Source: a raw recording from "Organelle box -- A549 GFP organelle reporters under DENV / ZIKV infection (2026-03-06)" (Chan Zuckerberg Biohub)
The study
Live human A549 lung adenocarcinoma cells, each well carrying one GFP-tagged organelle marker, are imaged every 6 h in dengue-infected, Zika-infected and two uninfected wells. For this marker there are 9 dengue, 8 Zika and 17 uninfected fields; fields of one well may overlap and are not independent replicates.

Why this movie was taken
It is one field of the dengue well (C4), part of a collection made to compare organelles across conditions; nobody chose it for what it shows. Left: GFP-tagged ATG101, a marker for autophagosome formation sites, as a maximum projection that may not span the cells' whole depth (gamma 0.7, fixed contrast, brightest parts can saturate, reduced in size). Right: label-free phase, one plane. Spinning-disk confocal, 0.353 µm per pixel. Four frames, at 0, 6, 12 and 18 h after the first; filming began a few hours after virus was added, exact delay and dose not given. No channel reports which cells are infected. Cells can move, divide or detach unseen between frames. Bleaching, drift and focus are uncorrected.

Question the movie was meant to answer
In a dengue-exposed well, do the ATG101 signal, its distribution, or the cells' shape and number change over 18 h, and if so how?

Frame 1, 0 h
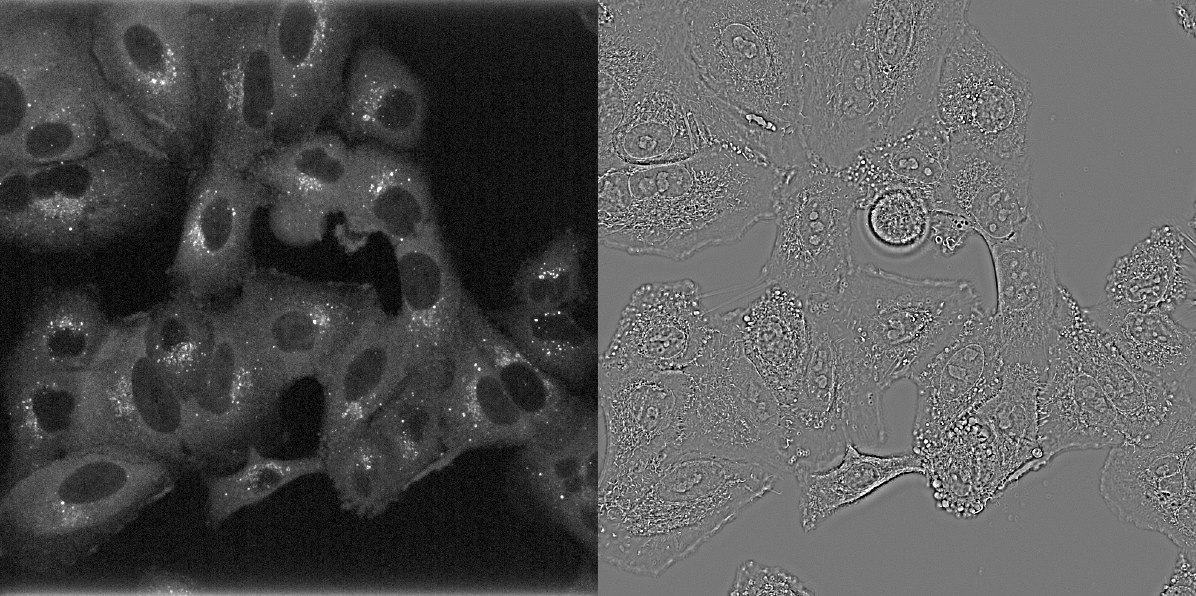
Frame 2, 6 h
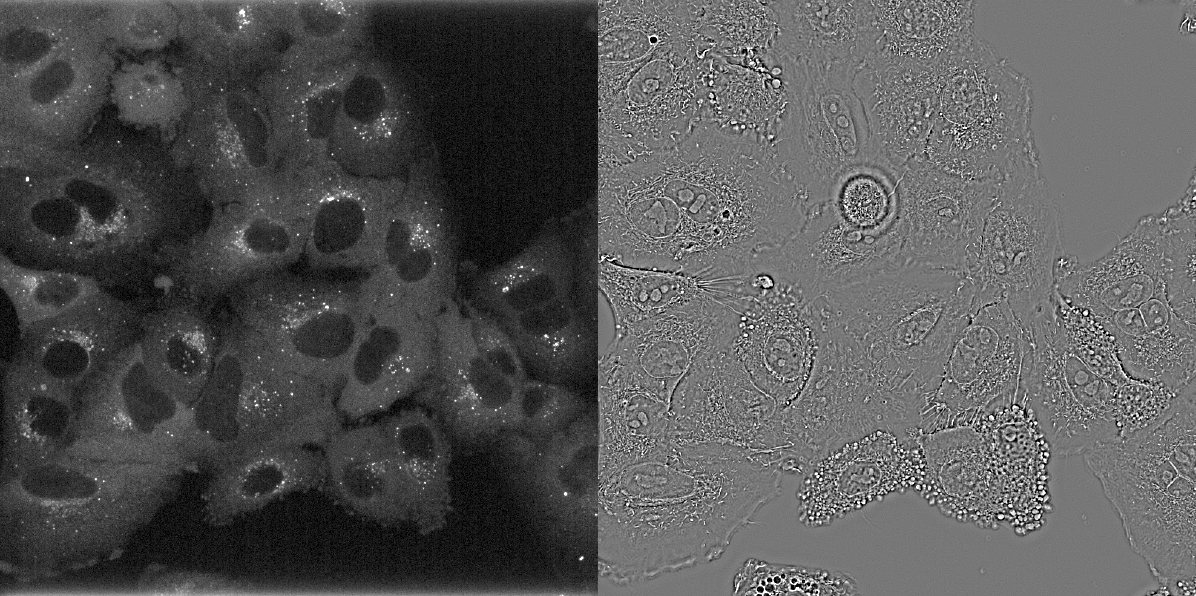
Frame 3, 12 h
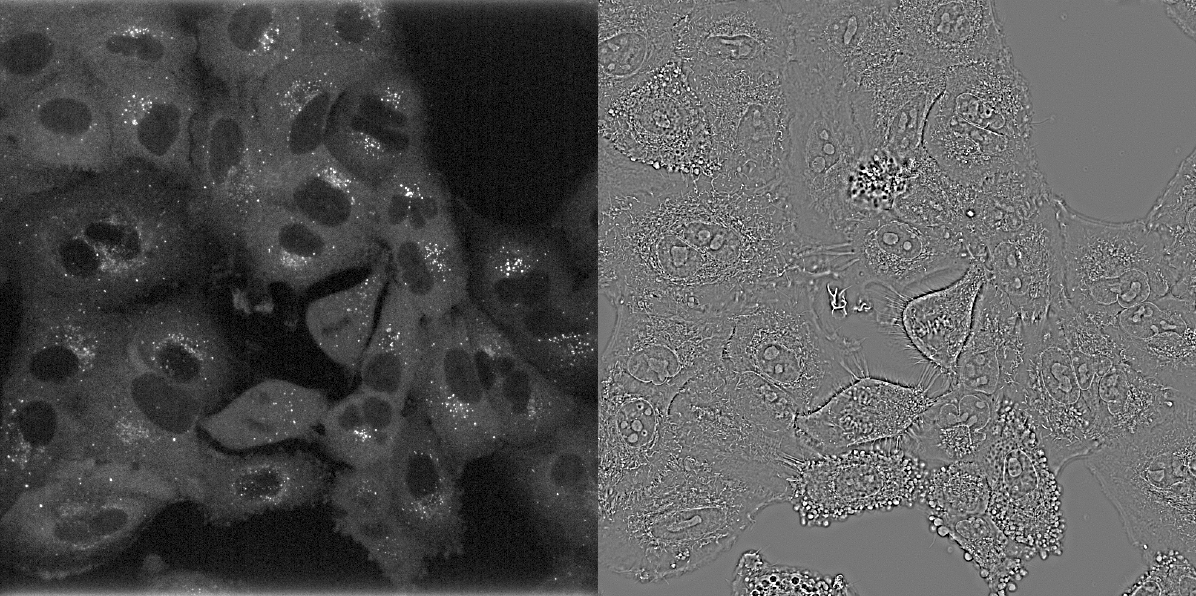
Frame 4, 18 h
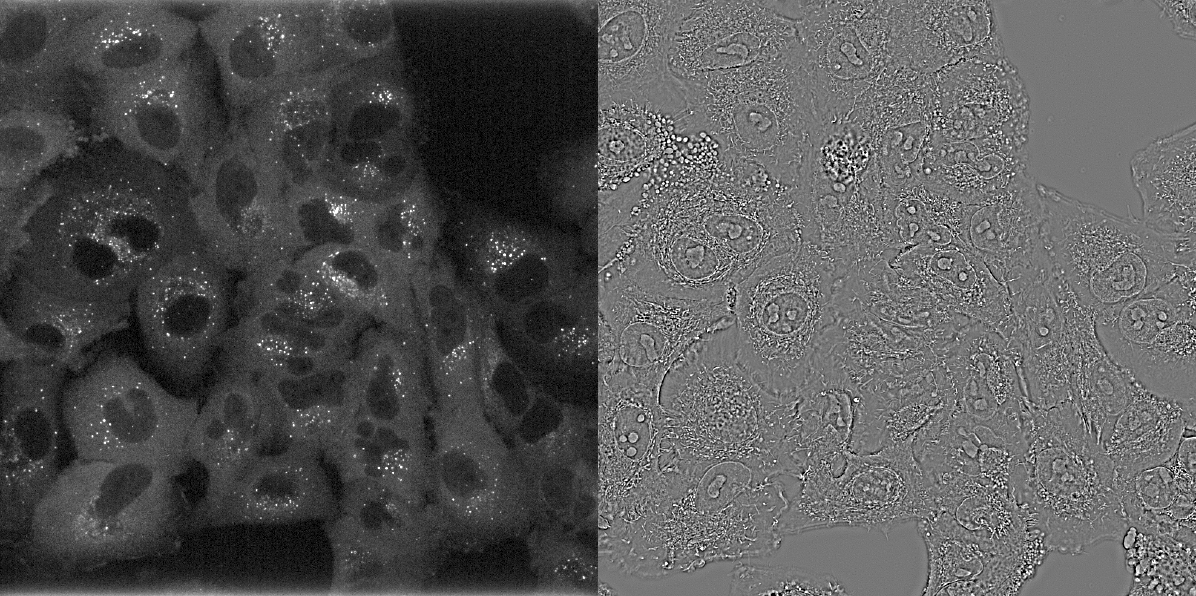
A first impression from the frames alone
ATG101 puncta change arrangement as well as number: compact one-sided clusters become coarser, separate dots around the nucleus. Seen: at 0-12 h most cells hold a fine, tight cluster on one side of the nucleus. At 18 h the left binucleate cell has discrete puncta reaching beyond the cleft between its nuclei, and the cell below it has an arc of separate dots around much of its nucleus. The notes report about 20% more puncta per cell area but do not treat the change in arrangement as its own event. Inference: initiation could be spreading over perinuclear ER, where dengue replication membranes form in other work; alternatively, lysosomes or stalled complexes could be enlarging and moving outward. Slightly sharper focus could separate dots that were blurred together, and crowding or medium depletion could act without virus.

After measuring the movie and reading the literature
Two cells' autophagy dots spread; most do not
In two cells of a dengue-exposed well the dots marking autophagosome formation lie further around the nucleus at 18 h than at 0 h, but nuclei across that field show no such change, and dengue-exposed and uninfected wells do not differ at 18 h.

ATG101 belongs to the ULK complex that starts autophagosomes. In these A549 cells it shows as a juxtanuclear cluster of dots over diffuse cytosol. The first reader saw one-sided clusters become separate dots around the nucleus by 18 h in a dengue-exposed field.

What the claim needs came out against it or cannot be run. Across all segmented nuclei of the field the arc holding 80% of puncta is 142, 143, 120 and 147 degrees at the four times; a uniform ring would give 213. It also does not change in pooled dengue nuclei (91 early, 43 late, p=0.87), and late dengue does not differ from late uninfected (57 nuclei, p=0.76), with other spot thresholds and after blur. Infection, ER and lysosome labels and replicate wells are absent.

For the two named cells the reader was largely right, 2 of 2: the binucleate cell's arc goes from 154-185 to 209 degrees and the rounded cell's from 116 to 213. The second was already spread at 6 h, and its identity between frames is inferred. They also show that the measure can detect the change. Nearest-neighbour distance in the field stays 2.06 um, where a 1.25-fold expansion would give 2.38, and spots do not widen.

Haze at puncta falls 40% in this field, and clearly in 5 of 6 movies, including 2 of 3 uninfected; in the third uninfected field the 8% fall is within error. The loss is local to puncta and cytosol dims only slightly, so uniform bleaching alone does not explain it. The cause is untested. A maximum projection of limited depth, reduced in size and shown with gamma, could make clusters look looser if cells flatten or shift in depth; height was not measured, and raw stacks were not available.

Measurements on the other side: median punctum contrast rises 24% here, 15% in Zika, 9% in DENV_2 and about zero in uninfected fields; after one blur for all, 25, 19 and 10% against 4-10% uninfected, so DENV_2 no longer stands apart. Slight sharpening from 0 h may add a little. Very wide arcs were 1 of 72 early and 3 of 34 late in dengue, against 4 of 81 and 1 of 43 uninfected (p=0.10 and 0.32), and less marked with the second cutoff. A responding subset remains possible.

No paper accompanies the data. The nearest opened paper reports more LC3 puncta in dengue-infected A549 at 36 h, and another reports ER converging near the nucleus in Zika infection; neither set of passages reports ATG101 redistribution. I count a field-wide, virus-linked rearrangement as not shown.

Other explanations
1. Dengue spreads initiation over perinuclear ER. Needs infection labels (dsRNA/NS3), an ER label and replicate wells; none exist here. Against: no change in angular spread over the field or in DENV_2. For: the two cells, and 3/34 very wide late dengue nuclei. About 4%.

2. Late rise in punctum contrast in virus wells, without rearrangement. 0 to 18 h: DENV_1 +24%, ZIKV_4 +15%, DENV_2 +9%, uninfected +2, -1, +2%. After the same 1 px blur: +25, +19, +10 versus +8, +10, +4%, so DENV_2 is then no different from uninfected. ZIKV_4 was higher from 0 h. One well per virus. About 10% as a virus effect.

3. Focus. The 1 px blur was the same for all frames, not matched per frame. The width index shows slight sharpening from 0 h (0.58 to 0.55) and none from 6 h (0.55); a 0.5 px blur of the last frame gives 0.61 and lowers contrast from 32.6 to 30.2. Focus may add a little to the change from 0 h but not most of the rise from 6 h. Phase sharpness is flat in DENV_1 (15.6 to 15.9). About 5% as main cause for the field; untested for single cells.

4. Enlarging lysosomes or stalled complexes: spots do not widen; no lysosome label, so untested.

5. Cell cycle, spreading, or a swapped identity in the rounded cell: plausible, untested. Its segmented nucleus grows from 502 to 1403 px, partly segmentation.

Rivals overlap.

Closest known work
Nearest opened: PMC8540618 (opened, passages). A549 with DENV2 at 36 h: more LC3 puncta and LC3-II than mock. Same cell line and virus species; differs in a downstream marker, fixed cells, a later time, and count not arrangement. Nothing new is left standing beyond the weak contrast lead.

PMC10754076 (opened, passages): Zika gathers ER into perinuclear compartments by clustering and convergence. It bears on the reader's ER inference; the passages read do not report ATG101, and describe convergence, not spreading.

PMC9667116 (not opened, abstract): Zika activates AMPK-ULK1 and lipophagy in Huh7; same initiation pathway, other virus and cells.

PMC8143212 (not opened, abstract): live ATG13 translocation in starvation and mitophagy; same complex, no virus.

PMC12849086 (not opened, abstract): peripheral lysosomes move toward the nucleus in amino-acid starvation; a lead only, opposite direction.

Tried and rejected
Tests that could not be run: infection, ER and lysosome labels, replicate wells, raw z-stacks, per-frame sharpness matching, tracking across 6 h gaps, and the unopened fields (9 dengue, 8 Zika, 17 uninfected exist; 2, 1 and 3 used).

Crowding of the 400 brightest puncta falls -11% in DENV_1, -23% DENV_2, -16% ZIKV_4, -30 to -32% uninfected, and after blur -15, -23, -21 and -22 to -33%. A fixed number over a growing area biases it, so it is not used for ranking conditions. A broader haze index (98th percentile) also fell in all six movies but rose from 12 to 18 h in DENV_2, un2_3 and un2_7.

Hand-seeded uninfected cells stopped on an empty nucleus mask; all-nuclei tests replace them. A check returned no output; rerun as a check. Nuclear segmentation misses pale nuclei and merges neighbours, which dilutes the angular measure. The gallery of wide uninfected arcs includes puncta of neighbouring cells, so it does not prove rings. Folders other4 and other10 were present unopened by me; only their grey-level percentiles were printed and they were not used.

